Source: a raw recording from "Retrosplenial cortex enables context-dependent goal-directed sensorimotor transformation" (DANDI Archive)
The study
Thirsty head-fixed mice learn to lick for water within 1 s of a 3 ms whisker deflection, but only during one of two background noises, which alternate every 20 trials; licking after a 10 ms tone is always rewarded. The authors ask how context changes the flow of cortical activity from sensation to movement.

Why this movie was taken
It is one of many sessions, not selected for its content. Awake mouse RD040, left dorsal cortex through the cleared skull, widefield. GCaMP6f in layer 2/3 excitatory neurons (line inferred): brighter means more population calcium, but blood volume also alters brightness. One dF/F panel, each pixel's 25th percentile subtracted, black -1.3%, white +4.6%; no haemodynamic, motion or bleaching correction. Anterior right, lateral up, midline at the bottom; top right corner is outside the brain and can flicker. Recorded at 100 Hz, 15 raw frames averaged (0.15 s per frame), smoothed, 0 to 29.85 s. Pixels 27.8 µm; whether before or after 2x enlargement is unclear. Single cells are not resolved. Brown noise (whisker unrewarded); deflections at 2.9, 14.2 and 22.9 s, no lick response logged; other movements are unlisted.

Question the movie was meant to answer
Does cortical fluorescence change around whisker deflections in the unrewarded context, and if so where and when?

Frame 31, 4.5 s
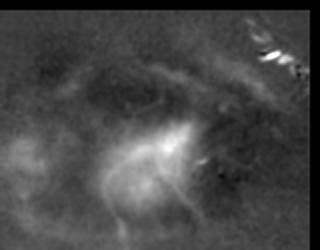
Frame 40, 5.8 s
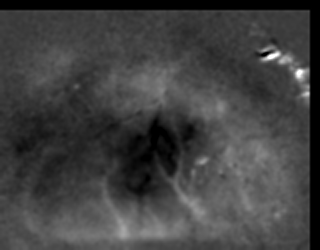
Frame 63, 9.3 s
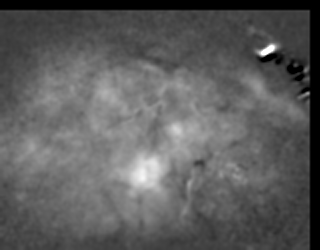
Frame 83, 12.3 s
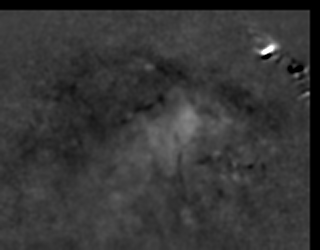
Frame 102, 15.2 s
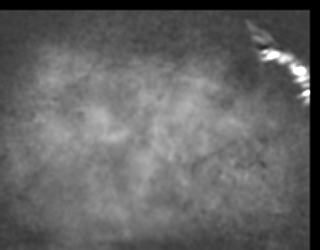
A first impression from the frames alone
A four-part pattern recurs with and without the whisker: limb focus, posterior patch and anterior-lateral strip bright, anterior cortex dark. Frames: near 4.2-4.5, 7.5-7.7, 13.2-13.5 and 22.9-23.3 s a compact central-medial focus comes with a brighter anterior-lateral strip, a posterior patch and relatively dark anterior, probably motor, cortex. Two instances follow a deflection, one precedes one, and one has none nearby. It differs from the brain-wide rises, where anterior cortex joins in. Inference: this is one stereotyped behaviour or network state, such as grooming, stepping or a postural push, with forelimb, face and visual or arousal parts. Alternatively, one fixed brain displacement produces the strip and the anterior darkening around a real limb signal.

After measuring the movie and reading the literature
Limb spot, bright edge, dark motor cortex recur
In four episodes within half a minute, with no licking logged, one mouse's probable hindpaw cortex brightened with a strip at the front-side edge of the view while front motor cortex was dim; small body movements are a likely but untested cause, and the strip and dimming may be movement or blood-flow artefacts.

What cannot be tested comes first: there is no body video, no blood-volume correction and no raw frames, so neither the movement nor motor-cortex suppression is shown. The full pattern appeared in none of five other movies.

What is seen is a likeness among four episodes in one mouse, at about 4.2, 7.5, 13.3 and 23.1 s. A patch of medial cortex brightens, the anterolateral edge brightens and anterior motor cortex is dim. Their maps correlate at 0.57 (p=0.014, optimistic because they were picked by eye). Of six focus peaks, four have dark anterior cortex and two do not. The three parts exceed threshold together in 23 frames, all in these episodes, in regions chosen from them.

The fourth part does not hold: the posterior patch hardly follows the focus (r=0.02) and its timing varies. Nor is the focus fixed. In the first event it moves within 0.3 s towards what the source's coordinates suggest is forepaw cortex; in the third and fourth it mostly stays at the probable hindpaw site (inference, uncertain scale). Related body adjustments fit better than one fixed act.

Anterior dimming is mostly a fall from an earlier high, starting 0.15-0.75 s before the focus in three events and already present in the first. Ebbing activity and blood volume could produce it; dark vessels are visible in the second event. The strip lies at the tissue edge and reverses in a later disturbance. Off-brain corner states resemble each other across events, which favours displacement; yet several matched frames lack the pattern, which speaks against displacement alone. Regressing out the corner leaves the first focus but reduces the others to about zero in absolute brightness.

Focus peaks occur in four of four other GCaMP clips and not in the one GFP clip, which supports calcium for the focus. Of 14 such peaks none has both bright strip and dark anterior cortex, and focus-anterior opposition is significant in one of four clips. GFP shows a faint bright-centre, dark-front map without calcium.

Processing matters. A fixed per-pixel percentile subtraction cannot create coincident changes, but it makes 'dark' relative; global-mean subtraction favours opposition, averaging over 0.15 s hides order, and a 30 s excerpt gives no rate.

The nearest paper opened, PMC7332290, already links hindlimb cortex to hindlimb movement in a licking task. Only the combination is left as new, in one mouse.

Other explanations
(1) Composite: real paw activity plus one displacement that brightens the edge and darkens the front. About 30%. For: strip at the tissue edge, reversing at 15.3-16.2 s; in 3 of 4 events a frame from another event is among the three nearest corner states. Against: matched non-event frames often lack the pattern (frame 102: focus 1.9, anterior +1.3; 128 and 115: focus 2.2-2.4, anterior +1.3 to +1.8; 120-121: focus negative); strip of 0.5-1.0% remains after corner and vessel regression. The corner is only an indirect motion readout.
(2) One stereotyped behaviour or network state (grooming, stepping) with true motor-cortex suppression. About 8%. For: three parts coincide only in these episodes; focus-anterior opposition also outside them. Against: variable patch and focus sequence, earlier anterior fall, full combination in 0 of 5 other movies.
(3) Entirely blood or motion. About 5%. For: dark vessels in event 2; GFP frame 182 shows a faint bright-centre, dark-front map matching the template at r=0.70. Against: GFP map is weaker (1st-99th percentile -0.71 to +0.43% against -2.17 to +1.32% in frame 51) and broad.
(4) Whisker-evoked sequence: about 2%; events 2 and 3 follow no nearby deflection.

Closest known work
Nearest: PMC7332290 (opened, keyword passages): head-fixed GCaMP mice with body video; hindlimb cortex correlates with hindlimb movement and ALM with tongue during a licking task. Same: limb-area activity with uninstructed body movement. Differs: movements measured, haemodynamic correction. Left as new: only the coincidence of a limb focus with a bright anterolateral strip and dim anterior cortex, 4 episodes in one mouse.
PMC9671502 (opened, passages): spontaneous limb movements decoded from widefield cortex; not this map.
PMC12871110 (opened, passages): recurrent cortical motifs and forepaw movement, convolutional NMF; different motifs.
PMC5328594 (opened, passages): recurring mesoscale motifs and inhibition/excitation cycles in spontaneous activity.
PMC11136495 (opened, passages): twitch, whisk and walk behaviours aligned to distributed neural groups.
PMC10097678 (not opened, abstract only): proprioceptive forelimb cortex.

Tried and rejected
First limb and strip regions misplaced, replaced. Corner and vessel regression was not decisive: it explains little of cortex outside events and over-corrects event 2. Whole-map matching gave middling matches in every movie, 0.70 in GFP, so map correlation alone cannot identify the pattern. Local focus against strip-minus-anterior gave r=0.72 here but -0.41, 0.00, 0.18, 0.14 in other GCaMP clips and -0.10 in GFP, using fixed positions. The automatic focus seed chose the forepaw-like spot. The apparent repeat in rec_16214535 was mostly vessel darkening. Literature searches found no paper on this exact combination.

